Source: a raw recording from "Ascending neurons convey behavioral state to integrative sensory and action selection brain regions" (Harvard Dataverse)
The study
A screen of ascending neurons, which project from the fly's ventral nerve cord to the brain. Axons were imaged in the neck connective by two-photon microscopy while tethered adult female Drosophila behaved on a ball, spontaneously or after CO2 puffs.

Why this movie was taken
There is one representative video for each of 50 driver lines, to record activity alongside behaviour; lines label different neurons and are not controls for each other. Top: side camera, fly facing right, scale unknown. Bottom: axon cross-section; cyan is OpGCaMP6f (calcium), red is tdTomato (activity-independent), whitish is both. White outlines and magenta numbers (0, 1) are burned-in ROI marks, not fluorescence. About 0.12 µm/pixel horizontally; vertical scale unknown. 30 frames/s, 0-9.97 s (seconds 47-57 of a 160 s composite, window picked automatically from fluorescence traces); the two-photon image updates only about 4.3 times/s. No CO2 puff is recorded. The panel is noisy, compressed and not dF/F, so small changes may be hidden; black margins are inferred to be padding or motion correction.

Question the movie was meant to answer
Does fluorescence in the marked axons change, and does any change accompany what the fly is doing?

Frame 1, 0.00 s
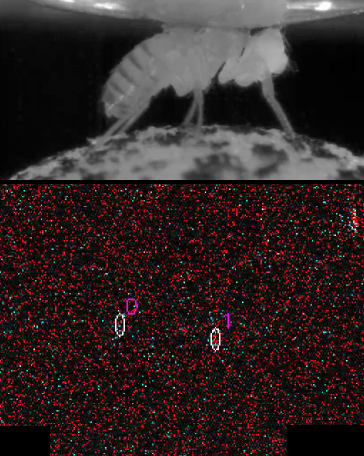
The fly's ascending neurons have their cell bodies and dendrites in the ventral nerve cord, where leg motor circuits and proprioceptive input converge, and send axons through the neck connective to the brain. From other work, such neurons can tell the brain what the body is doing, such as walking, resting or grooming. This line's two marked axons, probably a left-right pair, are cut in cross-section. When an axon fires, calcium enters through voltage-gated channels and OpGCaMP6f brightens, while tdTomato, indifferent to activity, shows where the axon lies and whether tissue has moved. The experiment asks whether calcium in these axons rises or falls as the tethered fly changes behaviour.

At present the fly seems to be supporting itself in a standing posture: the visible fore-, mid- and hindlegs all reach the ball, and none is clearly lifted or rubbing another. One frame cannot separate standing from a stance moment within a stride. Axon 1's outline holds a faint scatter of OpGCaMP6f together with some tdTomato, and axon 0's holds less, both only modestly above detector noise. The axons are therefore dimly labelled, and one scan cannot say whether their calcium is low. A small patch carrying both fluorophores lies far lateral to the pair, perhaps another labelled neurite.

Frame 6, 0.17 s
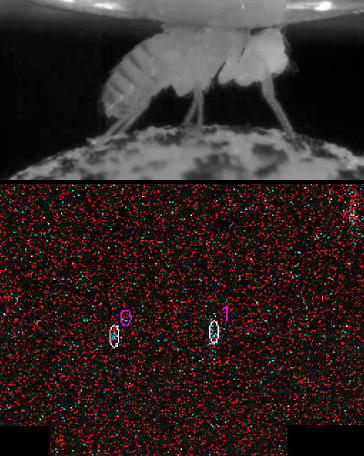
The fly is holding a quiet stance: all visible feet stay planted and the ball's pattern does not turn for 0.17 s. In walking flies a whole step cycle often takes about that long or less (as little as about 0.06 s at top speed, PMC3545443), so this favours true standing over a stance moment within a stride. The leg muscles are probably giving steady postural support, with little change in proprioceptive input to the ascending neurons.

Axon 0 now has a denser cluster of OpGCaMP6f inside its outline, while axon 1's signal stays about as it was, but this comes from a single new scan and is not good evidence of firing. In the previous scan, faint signal lay just outside the outlines, below axon 0 and above axon 1, and the outlines have since shifted in opposite directions, so better alignment could explain axon 0's gain. TdTomato also becomes a little denser in axon 0, which fits alignment better than calcium.

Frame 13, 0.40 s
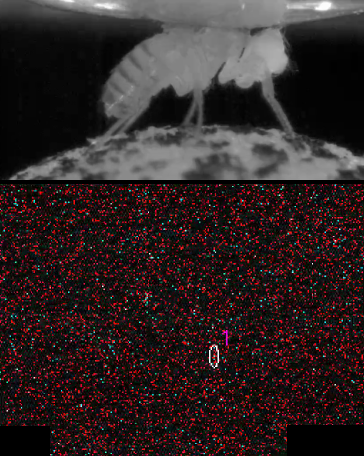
The fly starts to extend its proboscis while its legs keep a quiet stance: the mouthparts begin to lower beneath the head at about 0.37 s, every visible foot stays planted and the ball is still. Leg motor output is probably still steady postural support, so the new movement belongs to the head alone.

The abrupt change in the neck connective falls at this onset and is more likely tissue movement or failed alignment than both axons falling silent. In the one new scan, axon 1's outline has jumped and encloses almost no OpGCaMP6f signal, axon 0 has no outline, and the lateral patch has vanished. A calcium fall could dim OpGCaMP6f, but would not remove the patch's tdTomato, which does not depend on activity. The neck tissue has probably shifted sideways or out of the imaging plane, as head or neck muscles can make it do while the legs stay still. Faint OpGCaMP6f clusters outside the outline, one near axon 0's former place and one higher and nearer axon 1, could be displaced axons, but neither can be identified. Axonal calcium cannot be judged from this scan.

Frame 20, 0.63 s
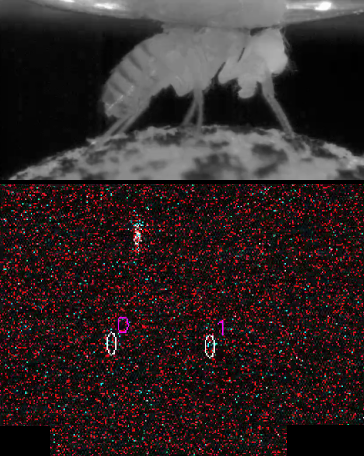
The fly drives its proboscis out while its legs stay in quiet stance: the mouthparts lower progressively beneath the head throughout the 0.23 s since 0.40 s, and all visible feet and the ball stay still. From other work, motor neurons in the brain's subesophageal zone drive this (PMC5315463), the main one by making muscle 9 swing the rostrum out of the head (PMC7316511). No CO2 puff is recorded and no food is visible, so the extension is probably spontaneous.

The earlier displacement in the neck fell at the onset of this extension, so head or neck muscles could have caused both.

The one new scan shows both outlines again and a compact patch with both tdTomato and OpGCaMP6f. It lies between the axons, nearer axon 0, and so is probably not the earlier lateral patch, which lay beyond axon 1; because it carries tdTomato too, it is better explained as tissue entering the plane than as calcium. A few OpGCaMP6f pixels lie inside axon 1's outline and hardly any inside axon 0's, so neither shows a convincing calcium rise as the extension proceeds.

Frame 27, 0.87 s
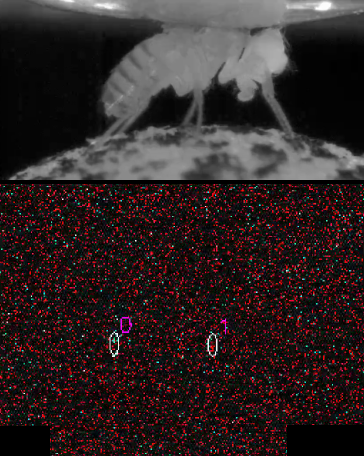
The fly finishes this small proboscis extension and then holds it: the mouthparts drop slightly further over roughly the first 0.1 s, then stay lowered until about 0.83 s, and the tip has just begun to lift by 0.87 s. The muscles driving the rostrum have probably gone from active protraction to sustained tension. The feet remain planted and the ball still, so the head's motor program runs without visible leg involvement.

In the neck connective, the compact patch carrying both fluorophores disappears in the one new scan. Losing tdTomato along with OpGCaMP6f points again to tissue moving out of the imaging plane or being misaligned, not to calcium falling. Yet the marked axons' outlines shift only slightly, so the patch is probably a separate structure that enters the plane briefly.

Axon 0's outline now holds a few OpGCaMP6f pixels and axon 1's hardly any. With tissue unstable and the signal near noise, this is not convincing evidence that either axon responds to the held proboscis.

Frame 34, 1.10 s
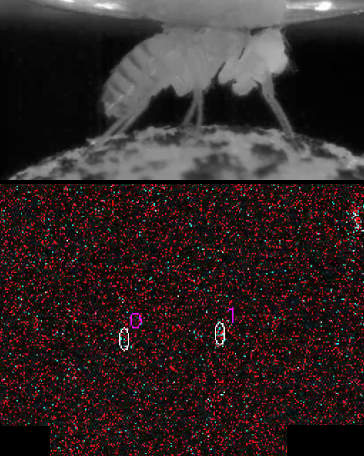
The fly ends its brief proboscis extension and draws the mouthparts back beneath the head. They rise steadily from about 0.87 s and fastest after about 1.00 s, and the tip folds backward as it rises, so the muscles holding the rostrum out have probably relaxed while retractors pull it in. All visible feet remain planted and the ball does not turn, so leg output is still probably postural.

In the neck connective, the one new scan arrives during retraction. A far-lateral patch carrying both OpGCaMP6f and tdTomato reappears, and both axon outlines shift the same way, toward that patch's side and slightly upward. Tissue moving back into the imaging plane explains this better than calcium, and proboscis or neck muscles may be pulling on the connective, though one scan cannot establish that link.

Axon 1's outline gains a few OpGCaMP6f and doubly labelled pixels, while axon 0's stays sparse. Better alignment could produce that gain, so neither axon shows a convincing calcium response to retraction.

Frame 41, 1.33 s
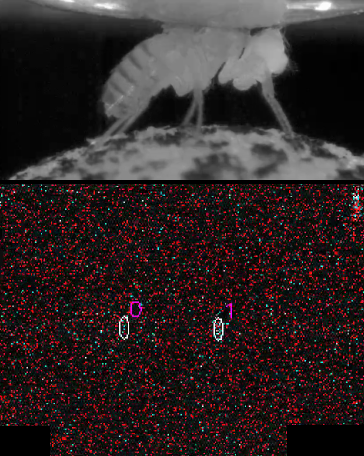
The fly continues to retract its proboscis: the mouthparts rise toward the head through the whole interval, gradually slowing, and at 1.33 s still hang a little below their resting place. The retractor muscles have probably done most of their work, perhaps helped by elastic recoil of the mouthpart cuticle. Every visible foot stays planted and the ball does not turn, so the proboscis returns in the same quiet stance in which it left.

In the neck connective, the far-lateral patch persists into the one new scan with both OpGCaMP6f and tdTomato, and it moves dorsally or ventrally in the same direction as the two axon outlines. That shared shift fits tissue moving within the imaging plane, though axon 0's outline moves about three times as far as axon 1's, so the tissue may also be deforming. Axon 0's outline stays sparse. Axon 1's gains OpGCaMP6f, but tdTomato becomes denser with it, so better centring of the axon explains the gain at least as well as calcium.

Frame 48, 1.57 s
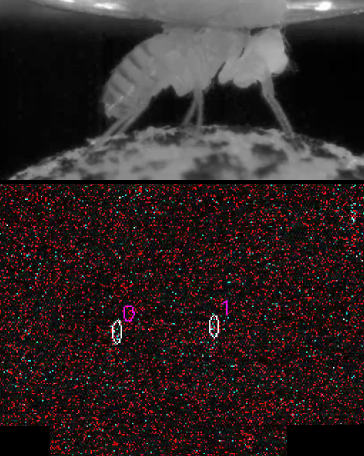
The fly completes the slow end of its retraction and is back in quiet stance with its proboscis almost fully drawn in: the mouthparts creep up a little further, every visible foot stays planted and the ball does not turn. Motor output to the proboscis has probably fallen close to resting tone, leaving mainly steady postural drive to the legs.

The neck tissue still seems to move. In the one new scan, both axon outlines shift away from the far-lateral patch's side, but in opposite directions dorsoventrally, which fits slight rotation or deformation better than a simple slide, unless alignment is at fault. The patch thins to a few pixels, mostly OpGCaMP6f, and its tdTomato nearly disappears. A calcium fall would not remove tdTomato, so the patch has probably slipped out of the imaging plane.

Axon 1 loses OpGCaMP6f and tdTomato together, and axon 0 is little changed, so neither axon shows a convincing calcium change after the proboscis movement.

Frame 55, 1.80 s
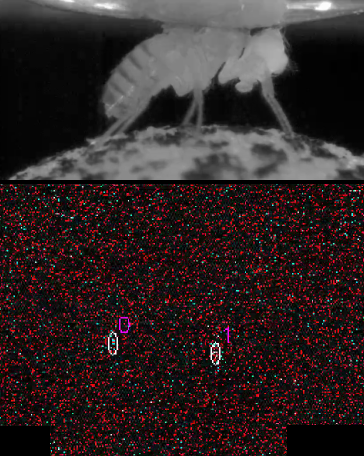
The fly starts a second proboscis extension: the mouthparts stay almost fully drawn in until about 1.70 s, begin to lower by 1.73 s, and protrude as a rounded tip beneath the head by 1.80 s. The rostrum protractor muscles have probably been recruited again, so the rest after the first extension was only a pause. The onsets are about 1.35 s apart, which hints at a repeated motor program, though two events cannot establish a rhythm. Every visible foot stays planted and the ball does not turn.

The one new scan again coincides with proboscis onset. Both axon outlines shift the same way dorsoventrally, axon 1's more than twice as far, and the lateral patch is no longer resolved. This strengthens the case that head or neck muscles pull on and deform the neck tissue.

Each axon's outline holds a small OpGCaMP6f cluster of about the same size, and axon 1's also holds dense tdTomato. With such movement, neither cluster is convincing evidence of firing.

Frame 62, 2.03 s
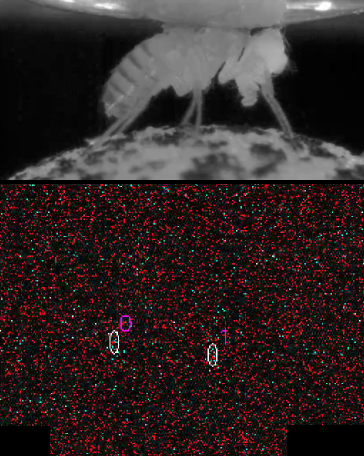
The fly drives its second proboscis extension further: the mouthparts lower steadily from 1.80 s and by 2.03 s form a longer, jointed projection below the head. The rostrum protractors have probably stayed active, and muscles that unfold the more distal haustellum may have joined them, although the side view does not resolve each segment. Every visible foot stays planted and the ball does not turn, so this remains a head movement performed in quiet stance.

In the one new scan, the two axon outlines barely move, coming only about 0.5 µm closer together. The neck tissue therefore seems to be displaced mainly as the extension begins and then to stay near its new place while the proboscis lengthens. Both axons lose part of the OpGCaMP6f seen at extension onset, and axon 1 loses tdTomato as well. Neither axon therefore shows a calcium rise that grows with the extension, though a weak response could be hidden.

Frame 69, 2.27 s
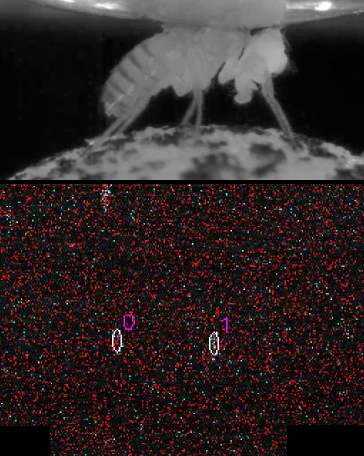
The fly holds its second proboscis extension briefly and then begins to withdraw it. The mouthparts lower slightly to their fullest extent by about 2.07 s, change little until 2.13 s, and from 2.20 s swing back toward the thorax and rise slightly. Protractor drive to the rostrum has probably fallen while retractors take over, as in the first cycle. All visible feet stay planted and the ball does not turn.

The one new scan arrives as withdrawal begins. A patch carrying both OpGCaMP6f and tdTomato appears dorsal or ventral to axon 0, at the field's edge. A doubly labelled patch also appeared during the first retraction, which fits the same movement bringing tissue into view, although the two patches may not be the same structure. Axon 1's outline shifts much farther than axon 0's, again suggesting deformation or imprecise alignment.

Axon 1 encloses a few OpGCaMP6f pixels and axon 0 hardly any, so neither shows a convincing calcium response.

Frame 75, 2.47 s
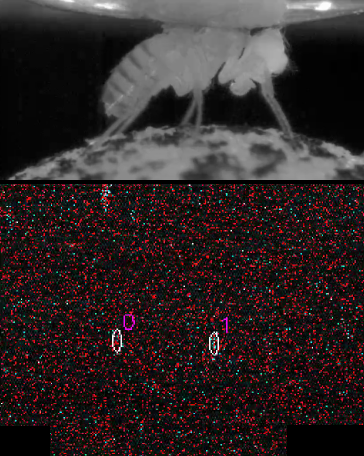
The fly withdraws most of its second proboscis extension, quickly at first and then more slowly, and the mouthparts still show beneath the head. The jointed projection shortens into a compact, rounded tip, fastest between 2.27 and 2.37 s, and keeps rising at a falling rate to 2.47 s. Shortening and rounding together suggest that the haustellum folds against the rostrum as retractor muscles pull the rostrum in, although the side view does not resolve the joints. As in the first cycle, retraction slows as it goes, probably because the retractors and elastic cuticle have done most of their work. All visible feet stay planted and the ball does not turn, so leg output still looks postural.

No new scan of the neck connective arrives in this interval. The unchanged OpGCaMP6f and tdTomato therefore say nothing about whether either axon responds during the main retraction, or whether the tissue moves with it.

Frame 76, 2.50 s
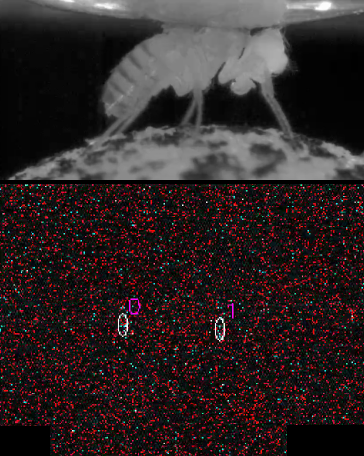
The fly is still drawing in its proboscis, though over this 0.03 s the rounded tip rises barely perceptibly beneath the head. The fast part of the retraction is over. All visible feet stay planted and the ball does not turn.

The neck tissue has moved since the last scan, which appeared as withdrawal began. Both axon outlines shift the same way, about 0.6 µm sideways and by similar amounts dorsoventrally, with their spacing preserved. This fits a nearly rigid slide, unlike several earlier scans that suggested deformation. The doubly labelled patch near the field's edge vanishes, and this slide would carry most of it out of view, so neither a calcium fall nor a change of focal depth is needed.

Axon 0's outline gains a few OpGCaMP6f pixels, and axon 1 keeps a short column of them while its tdTomato thins. Better alignment or noise could explain that, so neither axon shows a convincing calcium response to the second retraction.

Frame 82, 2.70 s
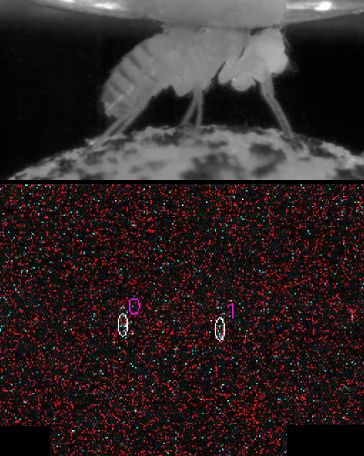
The fly keeps drawing its proboscis in, now slowly: the rounded tip rises gradually toward the head and flattens between 2.50 and 2.70 s, after the much faster withdrawal before it. This is a slow closing phase rather than a fixed hold. Low retractor activity, passive recoil of the mouthpart cuticle or gradual relaxation of the protractors could each produce this tail, and the side view cannot tell them apart. The first cycle also ended with fast retraction followed by slow settling, so the two cycles share a similar course. All visible feet stay planted and the ball does not turn, so the legs still seem to provide only postural support.

No new scan of the neck connective arrives, so the unchanged OpGCaMP6f and tdTomato cannot show whether either axon responds during this slow closing.

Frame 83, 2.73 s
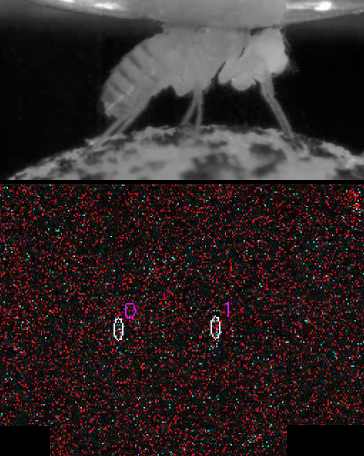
The fly stays in quiet stance with its proboscis almost closed: the mouthparts do not visibly move over this 0.03 s, every visible foot stays planted and the ball is still.

The neck tissue, however, has probably shifted again since the last scan. Both axon outlines move about 0.5 µm sideways with their spacing preserved, but in opposite directions dorsoventrally, which suggests slight rotation or deformation unless the motion correction is imprecise. Because the visible proboscis was only closing slowly, unseen neck or head muscles may contribute. A small, mostly tdTomato cluster appears far lateral on axon 1's side near the field's edge, perhaps tissue entering the plane, though one scan cannot establish that.

Axon 1's outline holds fewer OpGCaMP6f pixels than at 2.50 s and more in the tdTomato channel. Axon 0 keeps only a few. Given noise and misalignment, neither axon shows a convincing calcium change.

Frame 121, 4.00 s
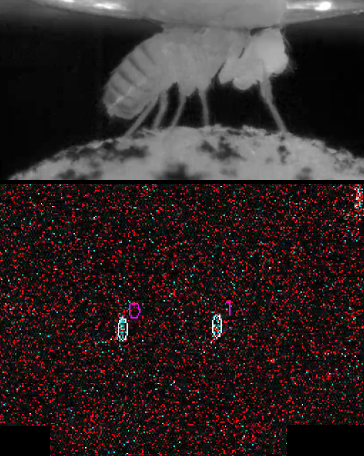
The fly goes from quiet stance into walking, and its axons show their first fairly convincing calcium rise, led by axon 0. A third proboscis extension begins at about 3.20 s with the feet planted, about 1.5 s after the second; the first two began about 1.35 s apart, so a loosely repeating motor program is possible. Feet stay down until about 3.5 s. By 3.57 s a foreleg has swung forward off the ball and the ball's surface is already running backward beneath the fly, quickly until 3.97 s, which fits forward walking. The proboscis withdraws as stepping proceeds. Descending drive has probably engaged leg circuits in the ventral nerve cord.

The axon outlines shift strongly in the scan at 3.20 s, again at extension onset. Axon 1 alone holds a modest OpGCaMP6f cluster then and at 3.43 s. Axon 0 first exceeds all its stance scans at 3.67 s, the first scan after stepping begins, and by 3.90 s both outlines are at their fullest so far, without a matching tdTomato gain. This favours calcium entry, probably from walking-related input, although the tissue is moving, the lateral patch has returned and alignment may contribute. Slow scans and indicator kinetics prevent saying whether firing preceded stepping.

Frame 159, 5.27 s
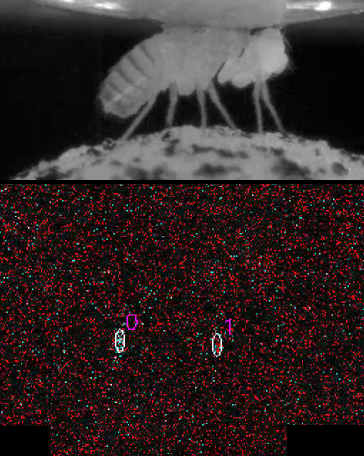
The fly takes a halting bout of steps and then stops, and OpGCaMP6f stays raised through the bout in axon 0 more clearly than in axon 1. Mid- and forelegs swing in turn while the ball turns unevenly: its surface creeps toward the head at about 4.1-4.27 s, as in a backward step or turn, then runs backward in bursts, fastest near 4.9 s. By 5.07 s the ball has almost stopped, yet by 5.27 s some mid- and hind feet have been set farther forward, so leg circuits are probably still adjusting stance.

Axon 0 holds dense OpGCaMP6f in each walking scan, about three times its stance excess over background, supporting calcium entry from walking-related input. TdTomato rises there too in some scans, so better alignment may add to it, but at 4.60 s OpGCaMP6f stays high while tdTomato is at its stance level. Axon 1 stays raised through 4.37 s but is sparse from 4.60 s, although stepping continues. It is still bright at 4.13 s, when the lateral patch is hardly visible, so the patch is a poor guide to whether axon 1 is in the plane, though slipping out of plane could still explain the loss. No new scan follows 5.07 s, so any calcium decay after stopping is unseen.

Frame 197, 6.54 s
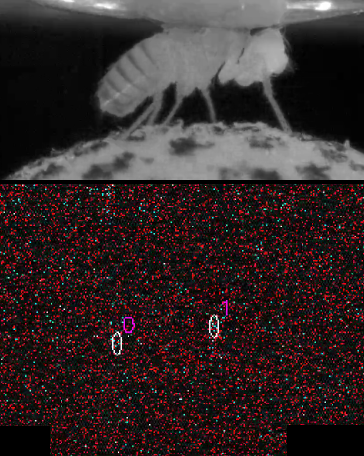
The fly pauses briefly and then begins a second walking bout, and axon 0's calcium signal rises at its start but does not last through it. All feet and the ball are still until about 5.43 s. By 5.50 s a foreleg has lifted and the ball is turning; forelegs swing far forward repeatedly up to about 6.3 s, and the ball's surface moves backward, fastest between about 6.0 and 6.5 s before slowing. Leg circuits have clearly re-entered stepping.

Axon 0's OpGCaMP6f thins in the pause at 5.30 s and is dense again in the scans at 5.53 and 5.77 s, with little tdTomato change, as expected if walking-related input drives calcium entry. By 6.00 s it has fallen by about half and it stays low through 6.47 s, just when the ball moves fastest. Axon 1 holds a weaker cluster from 5.53 to 6.00 s and then thins. These falls argue against a simple readout of walking speed; a signal tied to bout onset is possible. Axon 0's drop within one scan is quick for this indicator, however, and a patch at the field's edge near its side shows in the sparse scans at 5.30 and 6.47 s, so displacement could contribute to the dips.

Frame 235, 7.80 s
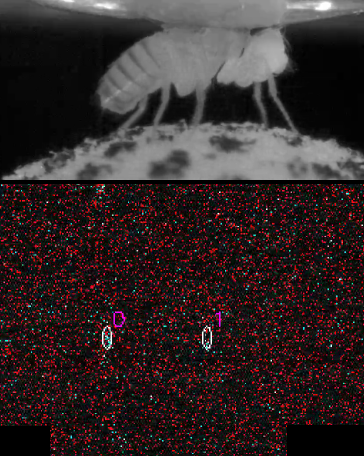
The fly ends its second walking bout and returns to quiet stance. Several legs are repositioned between 6.54 and 6.97 s while the ball's near surface moves toward the head, fastest near 6.7 s. That is opposite to the bout's main direction and fits a backward step or a turn. From about 7.0 s the feet stay planted and the ball is essentially still, so stepping drive has probably fallen back to postural support.

The two axons do not follow this sequence together. Axon 1 fills with OpGCaMP6f at 6.70 s, during this reversed movement and just as its outline shifts, then shows mostly tdTomato or noise in that channel at 7.17 and 7.40 s. Axon 0 stays sparse there but gains a cluster at 7.63 s, over 0.6 s into stance, too late for a simple walking readout. It could reflect sparse spontaneous firing, postural input, or better alignment, since tdTomato also becomes somewhat denser.

The field-edge patch is also present when axon 0 is clustered, so it is not a reliable marker of axon 0's displacement.

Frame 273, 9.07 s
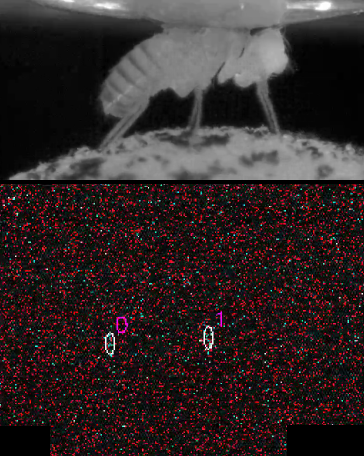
The fly goes through a third bout of stepping and returns to quiet stance. Stepping starts at about 7.95 s, and the ball's surface then moves backward beneath the fly until about 8.75 s, which fits forward walking. Forelegs swing up in front of the head again and again, for example at 8.17, 8.24, 8.44, 8.54 and 8.64 s, with both forefeet down in between, so these are rapid repeated swings rather than one held reach. By 8.90 s the feet are planted and the ball has stopped, so leg output has probably become postural again.

Axon 0's stance cluster has thinned by the scan at 7.87 s, just before stepping. Both axons gain OpGCaMP6f at 8.10 s, the first scan after stepping begins, axon 0 more; both then decline through 8.57 s although the ball is still moving fast. Axon 1 clusters again at 8.80 s, as stepping ends. A rise at bout onset would match axon 0's behaviour in the two earlier bouts, but at 8.10 s both outlines shift and the field-edge patch grows with both fluorophores, so tissue movement could contribute.

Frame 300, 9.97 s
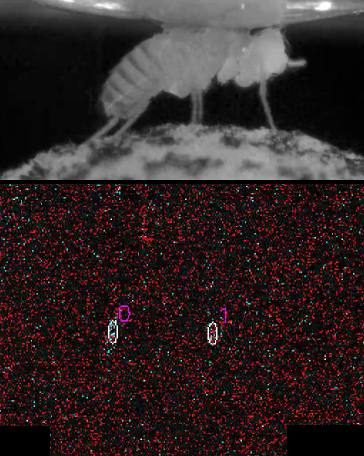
The fly leaves quiet stance for a fourth stepping bout, and both axons again gain OpGCaMP6f signal once it is moving. From about 9.2 s, with the feet planted, the mouthparts lower slightly and stay there, far less than in the three earlier extensions. Feet stay down until about 9.5 s. By 9.54 s a foreleg and a hindleg have lifted; by 9.80 s the ball's surface has run backward beneath the fly, fitting forward walking. Forelegs then swing far ahead in quick succession, meeting the ball between swings, and one is caught level before the head at 9.97 s.

Axon 0 holds only a modest cluster in stance and is sparse at 9.50 s; at 9.73 s, the first scan after stepping begins, both axons are fuller, axon 0 more. At 9.97 s axon 0 stays clustered while axon 1 shows mostly tdTomato or noise in that channel. Walking-related input probably contributes, but at 9.73 s axon 1's outline distorts and the doubly labelled edge patch brightens, so displacement could too. Across the movie, axon 0 brightens in the first scan after each of four stepping onsets but follows continued stepping only loosely, and axon 1 is less reliable; neither yields a secure walking code.

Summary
Ascending neurons collect motor and proprioceptive signals in the ventral nerve cord and carry them through the neck connective to the brain. Firing admits calcium and brightens OpGCaMP6f, while tdTomato helps reveal tissue movement. From 0 to about 3.5 s the fly stood quietly but extended its proboscis from about 0.37, 1.72 and 3.20 s. Both axons stayed dim, and their outlines often shifted. Stepping began at about 3.5 s; OpGCaMP6f gathered in axon 0 by 3.67 s and in both axons by 3.90 s. Axon 0 stayed bright through halting steps until about 5 s, was dimmer in the pause at 5.30 s, and rose again at 5.53-5.77 s as a second bout began. It was low from 6.00 to 6.47 s, when the ball moved fastest. Bouts starting near 7.95 and 9.5 s brought smaller gains, and axon 0 also clustered in stance at 7.63 s. Walking-related input probably contributes to these calcium rises.

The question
The movie answers partly. OpGCaMP6f changes clearly in axon 0: its excess over background is about three times larger at 3.67-5.07 s than in the stance before, while tdTomato rises less. Its brightness goes with ball speed only moderately (rank correlation about 0.5); axon 1's relation is weak (about 0.2) and its gains are brief, mainly 3.90-4.37 s. The match is loose: axon 0 is dim at 6.00-6.47 s during fast stepping and clustered in stance at 7.63 s. Proboscis extension brings no convincing rise. Tissue displacement, noise and about 4 scans per second leave open how much is calcium and whether firing precedes stepping.

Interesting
1. The fly extends its proboscis repeatedly with its feet planted and no visible food, and each of the three onsets falls in a scan where the axon outlines jump or one is lost. The movements are clear; a mechanical link is moderately likely, since outlines also shift, usually less, in quiet stance and during walking. In this type of preparation much of the thoracic gut is cut (PMC6197219), so head and neck muscles are likelier causes than the gut. Tracking tdTomato in 3D while activating proboscis motor neurons would test it.

2. Axons 0 and 1 diverge, as at 4.60-5.07 s, when axon 0 stays bright and axon 1 is sparse. In another ascending line, left and right axons were almost perfectly correlated (r 0.96, PMC6197219). If these two are a left-right pair, their divergence could reflect side-specific leg input or turning; confidence is low, because axon 1 may leave the plane. Volumetric, ratiometric imaging with ball rotation and tracking of legs on both sides would test it.

3. Axon 0 brightens in the first scan after each of the four stepping onsets (3.67, 5.53, 8.10 and 9.73 s) and in the second and third bouts fades while stepping continues. It may report the start of walking more than its speed. Confidence is low to moderate, as four events overlap tissue movement. Faster imaging aligned to many bout onsets, with a calcium-insensitive control, would test it.

